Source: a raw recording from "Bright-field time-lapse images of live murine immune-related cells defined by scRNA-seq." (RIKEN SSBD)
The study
The depositors filmed single live mouse cells in bright field, then isolated each with an automated cell picker and assigned its type by single-cell RNA sequencing. One set covers three cell lines (T cell, leukemia, hematopoietic progenitor), apparently imaged as a mixture (inferred from the file name); another covers primary blood CD4+ T, CD8+ T and B cells.

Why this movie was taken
It is one of many recordings in a collection pairing a cell's label-free appearance over time with its sequenced type. This cell was assigned to the hematopoietic progenitor line. No treatment, stimulus or control is recorded; medium, temperature and substrate are unknown. Single greyscale panel, transmitted light, one focal plane, 20x objective (Nikon Ti2-E); brightness is optical contrast and depends on focus, not a reporter. 30 frames, 1 min apart, 0 to 29 min. The field is a 32 x 32 µm crop, enlarged 4x to 0.08 µm per pixel, with fixed contrast and no frames dropped or averaged. The crop appears to be re-centred on the cell in each frame (inferred), so travel across the dish cannot be read. It was not chosen for any event and may be uneventful.

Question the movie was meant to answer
What do the outline, size, surface and internal texture of this cell look like over 29 min, and do they change?

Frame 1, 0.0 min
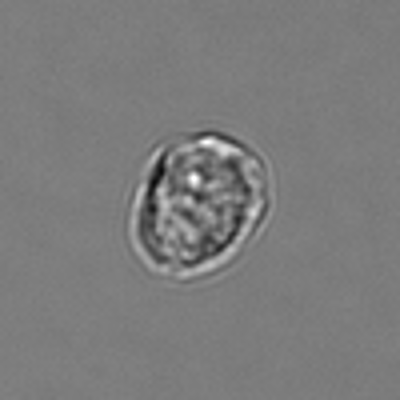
This is a single living mouse hematopoietic progenitor-line cell, its type assigned afterwards by sequencing. Cells of this kind typically carry a large nucleus in a thin rim of cytoplasm packed with ribosomes, mitochondria and vesicles. Beneath the membrane, an actomyosin cortex sets the shape: tension rounds the cell up, while local actin assembly or brief detachment of membrane from cortex pushes out ruffles or blebs. With no stimulus recorded, the movie probes how much this cortex and the contents rearrange spontaneously over half an hour.

At the start the cell is intact and compact but clearly oval, roughly 10 by 12 µm, so cortical tension is probably not uniform. The margin is smooth and continuous around one broad end, but the opposite end is uneven, with a shoulder where a long flank meets a domed cap and a slight corner on the other side. The cap could be a low protrusion or a fold of cortex; one frame cannot tell. No long pseudopod or uropod is visible. The interior is densely granular, with one highly refractile spot that may be a lipid droplet or vesicle, and no nuclear boundary can be traced. Nothing suggests lysis or division.

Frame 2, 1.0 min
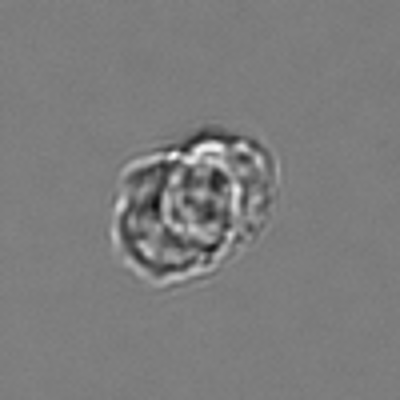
Within one minute the progenitor reshapes itself from a compact oval into a lobed body, so its cortex is mobile and its tension is probably uneven. A broad bulge with a faint outer edge now extends from one flank, a notch separates the domed cap from the swollen opposite side, and the outline widens to roughly 13-14 µm at its longest. Local actin assembly or pressure-driven blebbing could push out lobes this fast. The bulge contains granular texture rather than the clear cytoplasm typical of a fresh bleb, which slightly favours a broader cortical deformation. Rolling of an already asymmetric cell could produce part of the change.

Inside, a rounded boundary about 6-7 µm across has become visible. It may be the nuclear envelope or a surface lobe overlapping the body; without a nuclear marker, neither can be confirmed. The refractile spot is no longer recognisable, probably because it moved or left the focal plane. The margin remains continuous, with no sign of lysis.

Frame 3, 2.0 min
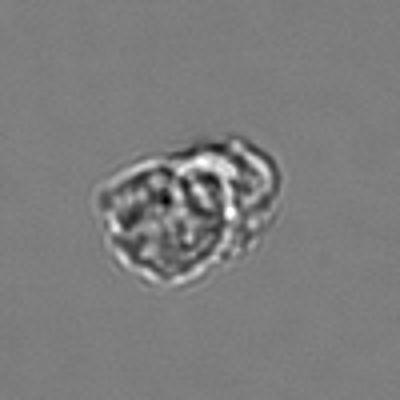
The progenitor keeps its side lobe and lengthens along the axis through it, reaching about 15 µm, so its shape is becoming more polarised. The lobe now has a sharper, thicker-looking margin at its outer end, while its lower flank stays faint and holds a few small granules. A strengthening actin cortex could firm that margin, as happens when blebs mature in other cells, although an actin-driven pseudopod or the lobe moving into focus would look similar. The opposite pole has drawn out into a blunt corner, so the deformation involves the whole cell. Without travel or a marker, neither end can be called the front.

The rounded internal boundary has lost its closed outline: the arc facing the lobe remains and runs into the margin of the main body, while the inner arc has broken up. This weakens the nuclear-envelope reading and favours a fold or overlap where lobe meets body. The granules have also rearranged, through cytoplasmic flow, rolling or a focal shift.

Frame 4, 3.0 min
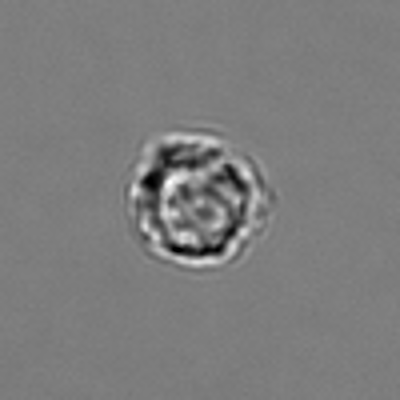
The progenitor gives up its elongated shape within a minute and rounds to about 10.5 by 11 µm, so the polarity suggested at 2 min was not sustained. The side lobe is gone as a distinct protrusion, leaving only a faint, low irregularity on one flank. Actomyosin contraction could have pulled it in, as in bleb retraction in other cells. Alternatively, the cell may have rolled so that the lobe now lies above or below the body. The smaller projected area fits either, and does not by itself show a loss of volume.

Rounding is incomplete: a shallow cap still bulges from one side, set off by a slight notch, so cortical tension is probably still uneven. An inner rounded boundary, about 7 µm across, is again visible and sits off-centre within a darker rim. This revives the nuclear-envelope possibility, though an overlapping cortical fold or defocus could produce it too. The margin remains continuous, with no sign of lysis.

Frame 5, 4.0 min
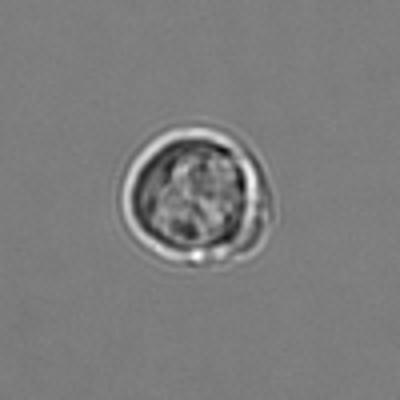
The progenitor completes most of its rounding: the cap and notch have merged into a smooth, nearly circular body about 10.7 µm across, suggesting that cortical tension has evened out around most of the surface. The exception is the flank that held the faint irregularity at 3 min, where a crescent, whose faint outer edge stands up to about 1.7 µm off the body's margin, now wraps one side. This site is therefore still deformable, and the earlier lobe may not have been fully withdrawn.

The crescent looks largely free of granules, and the body's own margin continues beneath it. That fits a shallow bleb, in which membrane lifts off the cortex and fluid fills the gap, better than the granular bulge at 1 min did. A thin actin-driven ruffle or a fold seen edge-on remains possible.

The closed inner boundary has gone and fine granularity fills most of the interior, so that outline was not a stable view of the nucleus; rolling or a focal shift could explain its loss.

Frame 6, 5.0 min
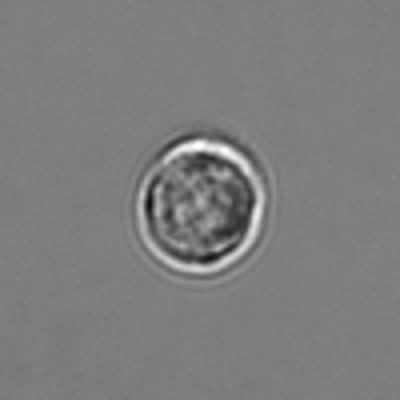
The progenitor has lost the thin crescent that wrapped one flank at 4 min and is now a compact, nearly round body of about 10 by 11 µm. If the crescent was a shallow bleb, the cortex could have re-formed beneath its membrane and myosin pulled it back; in other cells this takes around a minute. Rolling could equally have carried it above or below the body, so retraction is not proven.

Tension is probably still not fully even. A different sector, around the cell's upper pole, now has a strongly refracting margin that steps at one end, with a dark band less than 1 µm wide outside it. This could be a new low cap or fold, the old crescent rotated into a new position, or a locally tilted surface out of focus.

Inside, broken arcs run about 1 µm beneath parts of the margin. They would suit a large nucleus in a thin cytoplasmic rim, but diffraction from the cell edge could also produce them.

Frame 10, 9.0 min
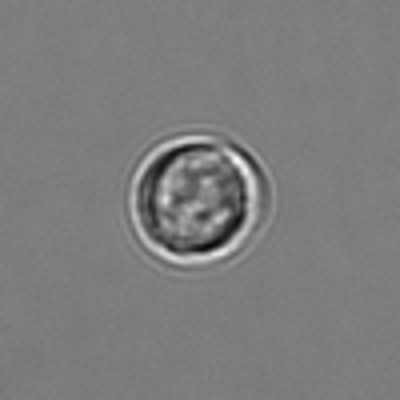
The progenitor stays rounded at about 10-11 µm from 5 to 9 min, without the large lobes of the first minutes, but its cortex is still restless. The shallow band at the upper pole persists to 8 min, weaker at 7 min. Blebs in other cells swell for 10-30 s and retract over 1-2 min [PMC4632591], so a stable low cap, a fold or a tilted surface now fits better than a single quick bleb. The granules keep a recognisable arrangement from 5 to 8 min, turning by no more than about 20° between frames, so the cell is not tumbling while the band persists.

Between 8 and 9 min that pole regains an ordinary margin, and a thin crescent, less than 1 µm deep and ending in a sharp notch, wraps the neighbouring flank. One cap may have flattened as another formed, or a bulge may have travelled around the cortex, as in the "circus movements" of other cells. Rolling is also plausible, because the granule pattern was lost as the crescent appeared. At 9 min the granular core lies off-centre, leaving a granule-poor rim opposite the crescent; this may be peripheral cytoplasm beside the nucleus, or overlapping cortex.

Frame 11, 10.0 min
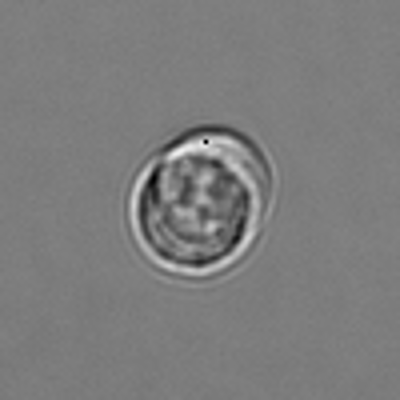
The progenitor enlarges its surface bulge. The crescent about 1 µm deep seen at 9 min is now a cap nearly 2 µm deep, stretching the cell to about 12 µm while the main body stays round at about 10 µm. One end of the cap remains near the earlier flank, but its notched end now lies beyond the upper pole. The bulge has therefore widened in one direction, and rotation alone cannot explain its growth.

The cap has little granular content, and an arc of the body's margin continues beneath much of it. That favours a bleb whose membrane is peeling sideways from the cortex as fluid enters, though an actin-supported lobe or a fold is still possible. Opposite the cap, concentric arcs now border the granular core, in roughly the direction the notch shifted, so some rolling probably contributes. The sharp black dot in the cap is probably a clipped pixel, not a granule. The outer edge remains continuous, with no sign of lysis.

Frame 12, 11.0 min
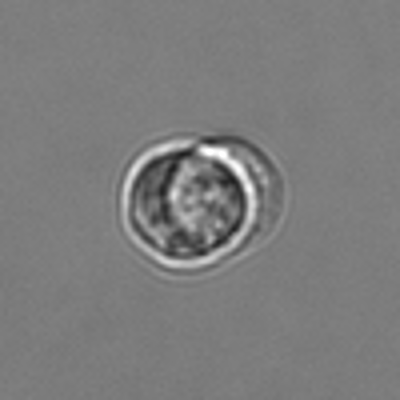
The progenitor keeps its surface bulge, and the bulge shifts around the cell instead of retracting. The cap still reaches about 2 µm beyond the body, much as a minute earlier, and the cell is about 12.5-13 µm long. Both ends of the cap have moved roughly 35-40° in the same direction, with the notch now at the upper pole, so the cap keeps a similar angular width. The granular texture of the core appears to have turned the same way, by about 50-60°, which favours whole-cell rotation over a bleb tearing along a stationary cortex. The notch has also reversed its previous movement, more like rocking than a steady circus movement.

The body's margin now runs continuously beneath the cap, and a few small granules lie inside it. The cap may therefore be an older bleb being filled by cytoplasm, or a cortical lobe; the clear-bleb reading at 10 min is weakened. A dark arc, about 3 µm inside the opposite margin, now borders the core. It could be a nuclear edge or an overlapping fold.

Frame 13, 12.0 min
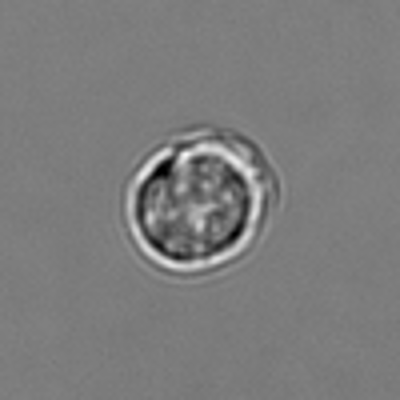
The progenitor appears to be drawing in its surface bulge. The cap now stands only about 1-1.4 µm off the body, down from about 2 µm, while the body stays round at about 10.5 µm. Its smooth outline has become stepped and creased, and small refractile pieces lie against the body's margin. In other cells, membrane crumples like this when a new actin cortex forms beneath a bleb and myosin pulls it back. An actin-driven ruffle folding over could look similar, and tilt of the cap could exaggerate the loss of height.

Both ends of the cap have moved back by about 30° together, the notch again lying beyond the upper pole, so its angular width has hardly changed. The cap has therefore become lower rather than narrower, and the reversed shift suits the whole cell rocking. The granules do not show a matching turn this time, so some tilt or rearrangement of the contents must also have occurred.

The dark arc inside the opposite margin has gone and granules fill the core, so that arc was not a stable view of the nuclear edge. The body's margin shows no sign of lysis.

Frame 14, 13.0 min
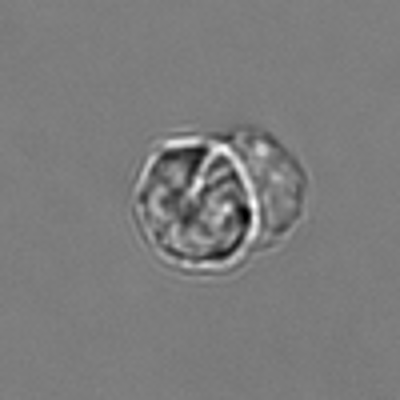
The progenitor expands its side lobe again. The lobe now reaches about 4 µm beyond the body along a base nearly 10 µm wide, stretching the cell to about 14 µm. The shrinkage at 12 min was therefore either a brief retraction or partly a tilt of the lobe.

Several granules now lie inside the lobe, so it holds cytoplasm rather than only clear fluid. This favours a broad cortical lobe or a mature bleb filled by cytoplasmic flow. Its fainter contrast suggests it is thinner than the body or lies at another height. Rolling could have exposed more of it.

The notch has become a crease running about 4.5 µm into the body and meeting the lobe-facing margin at a pointed apex. Uneven contraction may have folded the cortex, or one lobe may overlap another; the fine parallel bands beside the crease are probably diffraction. The crease is one-sided and does not cross the cell, so it is not evidence of cytokinesis. The outline shows no sign of lysis.

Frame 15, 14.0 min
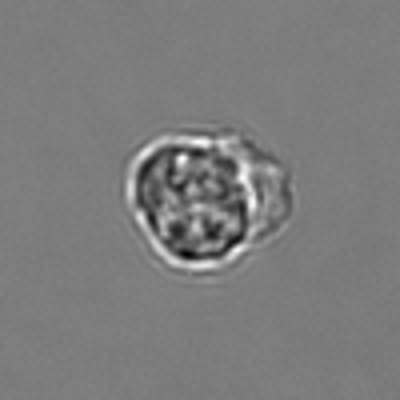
The progenitor partly draws in its side lobe and smooths out the crease. The lobe now reaches about 3 µm beyond the body, down from 4 µm, on a slightly narrower base, and its outline has become angular and stepped, much as it did at 12 min. Actomyosin contraction that crumples membrane as it pulls would explain this, and repeated swelling and shrinking on this flank suggests a persistently weak or active patch of cortex. Rolling that hides part of the lobe remains possible.

The crease has vanished within a minute and the body is again a single rounded outline, about 10.5 µm across, so it was a transient fold or overlap rather than a lasting furrow. The margin between body and lobe is now broken near its upper end, probably through tilt or focus, though the two may be merging there.

The granules have rearranged throughout the body, with a new refractile spot near the upper margin, which also suits rolling or a focal shift. No nuclear edge is traceable, and nothing suggests lysis.

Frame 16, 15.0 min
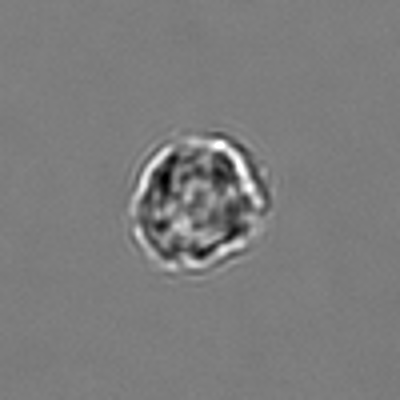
The progenitor loses its 3 µm side lobe within a minute and becomes compact again, about 11 by 10.7 µm, repeating the rapid loss seen at 3 min. The angular, stepped lobe outline at 14 min fits a lobe already being pulled in by actomyosin, with its cytoplasm probably returning to the body. Rolling could instead have carried the lobe above or below the body; the widespread granule rearrangement and loss of the refractile spot keep that open.

The cell does not relax into a smooth sphere. Two flattened flanks meet at a blunt corner on the side that held the lobe, and a small notch indents the lower margin, so tension is probably uneven, perhaps where the cortex is still contracting. A faint trace outside the upper flank may be leftover membrane. The margin fades at the corner and a few other points, more likely through tilt or focus than rupture, since the granular contents remain contained. No nuclear edge is traceable.

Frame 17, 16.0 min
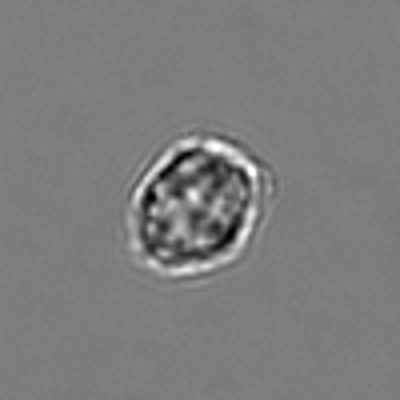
The progenitor smooths its surface after losing its lobe but stays elongated: the lower notch of 15 min has closed and the blunt corner has softened, leaving a tilted oval of about 10 by 12 µm, roughly a fifth longer than wide. Local kinks in the cortex have therefore relaxed, while tension across the whole cell is probably still uneven. The body's margin is now traceable almost all the way round, which supports reading the earlier gaps as tilt or focus rather than rupture.

One flank remains different. Where a faint trace lay outside the body at 15 min, a short, granule-poor crescent now stands about 1 µm off the margin and fades as it runs down the side. It could be membrane not fully drawn in, a new shallow bleb, or the edge of a lobe that rolled mostly out of view. Its spacing is also that of the ordinary diffraction fringe around this cell, so it is weak evidence for a surviving bulge.

The small refractile granules no longer hold their places. Part of the pattern may have turned with the cell by some 10-30°; cytoplasmic flow or a focal shift could account for the rest. No nuclear edge can be separated from the band beneath the margin.

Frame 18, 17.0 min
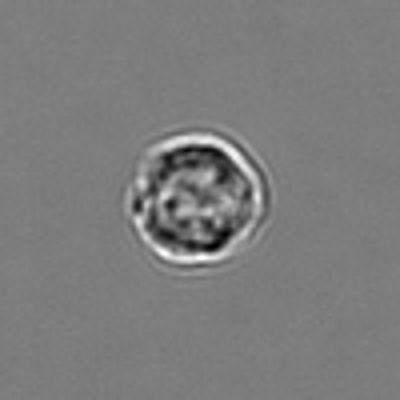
The progenitor rounds up further, from the oval of 16 min to about 10.5 by 10.3 µm, so cortical tension is probably more even around most of the surface. No lobe has regrown in the two minutes since the last one disappeared.

Two small sites remain irregular. The granule-poor crescent no longer stands off the upper part of its flank; only a short, faint edge remains lower down, beside a slightly flattened stretch of margin. It may have been mostly drawn in, or rotated along the flank. On the opposite side, the margin is interrupted by a dark spot beneath a faint outer edge less than 1 µm off the body, perhaps a small bleb, fold or vesicle near the membrane. Local tilt or focus could also break the margin here, and nothing suggests leakage.

A curved boundary now lies about 2 µm inside that margin, partly enclosing a core roughly 6 µm across. It could be a nuclear edge, but similar arcs have vanished within a minute.

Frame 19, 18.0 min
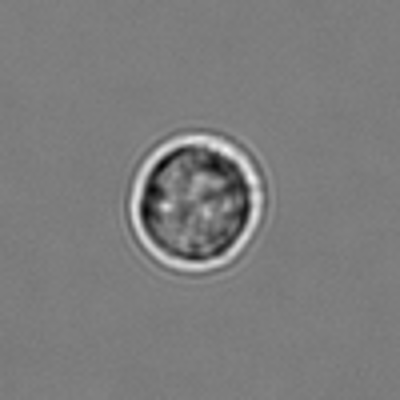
The progenitor reaches its roundest, smoothest outline so far, about 10.4 by 11 µm, so tension in the actomyosin cortex is probably nearly even around the visible edge. Both irregular sites of 17 min have gone: the margin has closed over the dark spot on one flank, and the faint edge and flattened stretch opposite have merged into the curve. Small folds or blebs could have been drawn in and smoothed within the minute, though rolling or a focal shift could also hide them, or a lobe above or below the body. The now continuous margin supports reading the gap at 17 min as local tilt or focus rather than rupture.

A slight kink and uneven thickness remain along the upper flank on the former lobe side, perhaps residual membrane folds.

Inside, the curved boundary around the core has vanished, so it was not a stable view of the nucleus. Finer, more even granularity with a few refractile spots replaces it, through rearrangement, rolling or a change of focal level.

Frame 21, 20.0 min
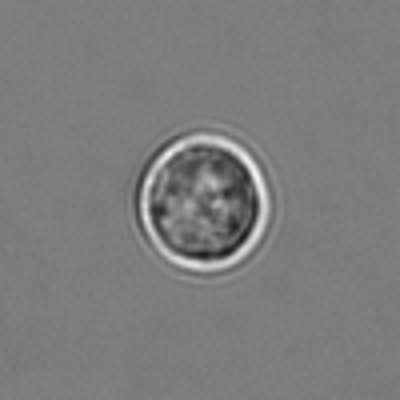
The progenitor stays rounded and smooths the last irregularity on its former lobe side: the slight kink at 18 min is gone by 19 min and has not returned. Residual membrane folds there were probably drawn flat by an evenly tensed actomyosin cortex, though a small rotation could also hide them. The cell is now about 10.3 by 11 µm with a continuous margin, and no lobe has reappeared since 15 min. The earlier quiet spell, from about 5 to 9 min, ended in renewed bulging, so this need not be a lasting change of state.

The outline is still faintly oval, and its long axis tilts differently at 19 and 20 min, consistent with small tension changes or rolling. A slightly broader dark band outside the upper flank opposite the former lobe may be a very low fold or local tilt.

Inside, curved bands beneath the margin at 19 min largely give way to diffuse granularity, and the refractile spots soften. Contents or focus therefore still shift, without a stable nuclear edge.

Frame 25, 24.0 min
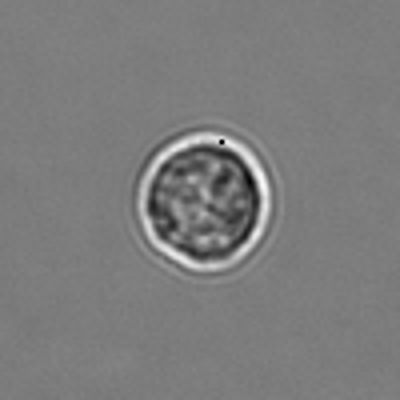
The progenitor stays rounded, about 10.5 by 11 µm at 24 min, and grows no lobe, but its cortex is working again in small ways. At 21 min the margin steps inward at a notch on the flank opposite the former lobe, where a broader dark band lay at 20 min; this supports a low fold or cap there. By 22 min the notch has closed into a blunt corner. At 23 min several flanks flatten, making the outline angular, and by 24 min most of it has rounded again, leaving one shallow dent on the lower flank.

Uneven actomyosin contraction could buckle and then smooth the surface like this, without enough membrane detachment or actin assembly to push out a lobe. The granules keep nearly the same arrangement from 20 to 22 min, with hardly any turn, so the notch that opened and closed then is probably a local deformation rather than a feature rolled into view. The arrangement is harder to follow afterwards. A dark granular patch holds nearly the same place from 23 to 24 min, which suggests that the new dent is local too, though less securely. No stable nuclear edge appears, and nothing suggests lysis or division.

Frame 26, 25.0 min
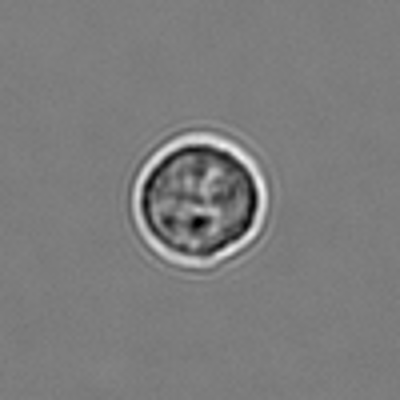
The progenitor stays rounded, about 10.7 by 10.9 µm, while its cortex keeps deforming on a small scale and no lobe regrows. The shallow dent seen on one lower flank at 24 min has smoothed into the curve, and a flattened stretch with a sharper step at one end now marks the other lower flank, about 60° around the cell. A weaker kink has also appeared on the flank above it. Local actomyosin contraction could have relaxed at one site and buckled the surface at others, but rolling could also have carried the dent round, so the local origin suggested at 24 min is less secure.

The dark patch that held its place from 23 to 24 min is gone, and two compact dark spots now lie in the lower half, the inner one strongest. No simple turn in the plane clearly links old texture to new, so tilting, a focal shift or movement of vesicles probably contributes. Whether these spots are organelles cannot be told without a label. The margin remains continuous, so nothing suggests lysis.

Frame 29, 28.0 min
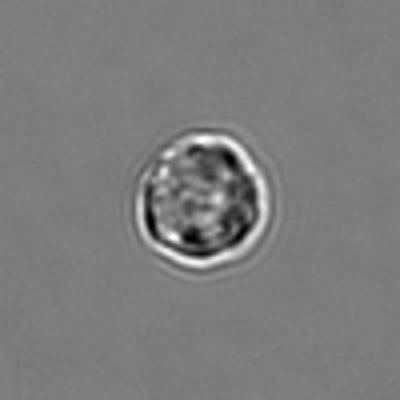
The progenitor first smooths, then crumples its surface again without regrowing a lobe, so its cortex becomes uneven while the body stays about 10.3 by 10.8 µm. At 26 min the step on the lower flank has softened. At 27 min a notch with a faint overlapping edge reappears there, and the flank above it draws into a blunt corner. By 28 min several flattened or slightly dented stretches make the outline angular, and the margin of the upper flank opposite that corner breaks up among small refractile pieces. Uneven actomyosin contraction could fold membrane in this way; small ruffles or blebs seen face-on are also possible. The contents remain contained, so local tilt or focus explains the gap better than rupture.

The inner dark spot of 25 min persists to 27 min, and a similar patch lies nearer the lower margin at 28 min, still beside a refractile spot. Large in-plane rotation is therefore unlikely, which favours local cortical deformation, although tilting could still contribute. The spot's identity remains unknown.

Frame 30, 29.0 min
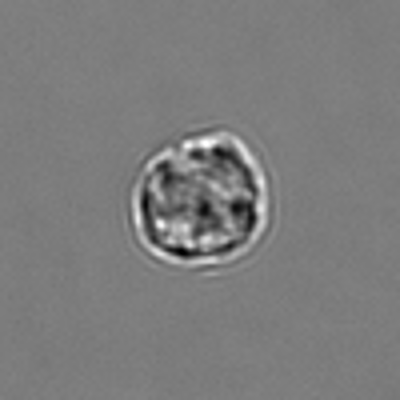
The progenitor probably turns by about a quarter turn in the plane while its surface stays uneven. The contents at 29 min best match those at 28 min turned by roughly 85-110°, which would carry the dark patch from the lower margin round to one side and the small refractile pieces from the upper flank to the lower one, where similar features now lie. The match is only moderate, so tilting, vesicle movement or a focal shift probably contributes too.

The upper flank now has a notch about 1 µm wide beside a low cap that runs to a blunt corner, while most of the remaining outline is smooth and the body stays about 10.8 µm across. If the cell did turn, this is not the stretch whose margin broke up at 28 min but one that was then continuous, so the step is new. Uneven actomyosin contraction could buckle the cortex here; a small bleb or ruffle, or a fold tilted into view, would look similar. Most of the margin is traceable and the contents remain contained, which supports tilt or focus over rupture.

Over 29 min, large lobes came and went until 15 min, followed by small deformations of a rounded cell, with no division or lysis.

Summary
A hematopoietic progenitor balances the tension of its actomyosin cortex against internal pressure. Even tension rounds the cell, while local weakening, membrane detachment or actin assembly can push out a lobe. This general knowledge frames the movie, which carries no molecular label.

The cell began as an uneven oval of about 10 by 12 µm (0 min), pushed out a side lobe and lengthened to about 15 µm (1-2 min), then rounded abruptly (3-5 min). A low cap or fold persisted to 8 min. A new crescent at 9 min grew into a cap about 2 µm deep by 10-11 min, became lower and creased at 12 min, and reappeared at 13 min as a granular lobe reaching 4 µm beyond the body. It was partly drawn in at 14 min and gone at 15 min. The cell was still oval at 16 min, smoothed to a nearly round outline by 18 min and stayed calm to 20 min. From 21 to 29 min it formed only small notches, dents and corners. Rolling or focal shifts may have produced some changes. Neither division nor lysis was seen.

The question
The movie answers this partly. The outline clearly changes: compare the compact cell at 5 min, the lobed cell at 13 min, the smooth cell at 18 min and the notched cell at 29 min. The main body stays about 10-11 µm across once rounded, and lobes lengthen the cell to as much as 15 µm (2 min). This shows no sustained growth or shrinkage in projection, but one focal plane cannot give volume. The surface alternates between smooth and lobed or crumpled. The interior remains granular, with refractile and dark spots but no stable nuclear edge. Its pattern is recognisable from minute to minute in some rounded spells (5-7, 20-22 and 25-27 min), and usually cannot be followed while lobes come and go. Texture changes are therefore the least certain, because rolling and focus also alter them, and the mechanism remains open.

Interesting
1. The cell shows two bouts of large lobes (1-2 and 10-14 min), separated by a calmer spell, then only small deformations. Its cortex may switch between weak and evenly tensed states. The shape sequence is fairly secure, but the switch is a guess. Two other cells of the same line in this collection differ: one kept pushing out granular lobes for most of its 29 min, the other stayed rounded with small notches and corners. Longer filming of many cells, with labelled F-actin and myosin, would test whether single cells switch.

2. The lobe at 13 min contains granules. Alone it is seen for only two frames, within the life of an ordinary bleb, which in other cells swells for 10-30 s and retracts over 1-2 min [PMC4632591]. If it continues the crescent of 9 min, the bulge lasted about 5 min, longer than that. It could be a mature bleb filled by cytoplasm or an actin-supported lobe. The granules are moderately certain, the mechanism and the continuity uncertain. Membrane and F-actin imaging every few seconds, with myosin or Arp2/3 inhibition, could separate these.

3. The cap shifts around the body by about 35-40° from 10 to 11 min and back by about 30° by 12 min, both its ends moving together. The granules appear to turn with it in the first step but not in the second. The cell may therefore rock, although a bulge travelling along the cortex is not excluded. Confidence is moderate for the first step and low for the second. Three-dimensional imaging with a nuclear label and surface-bound beads would distinguish them.

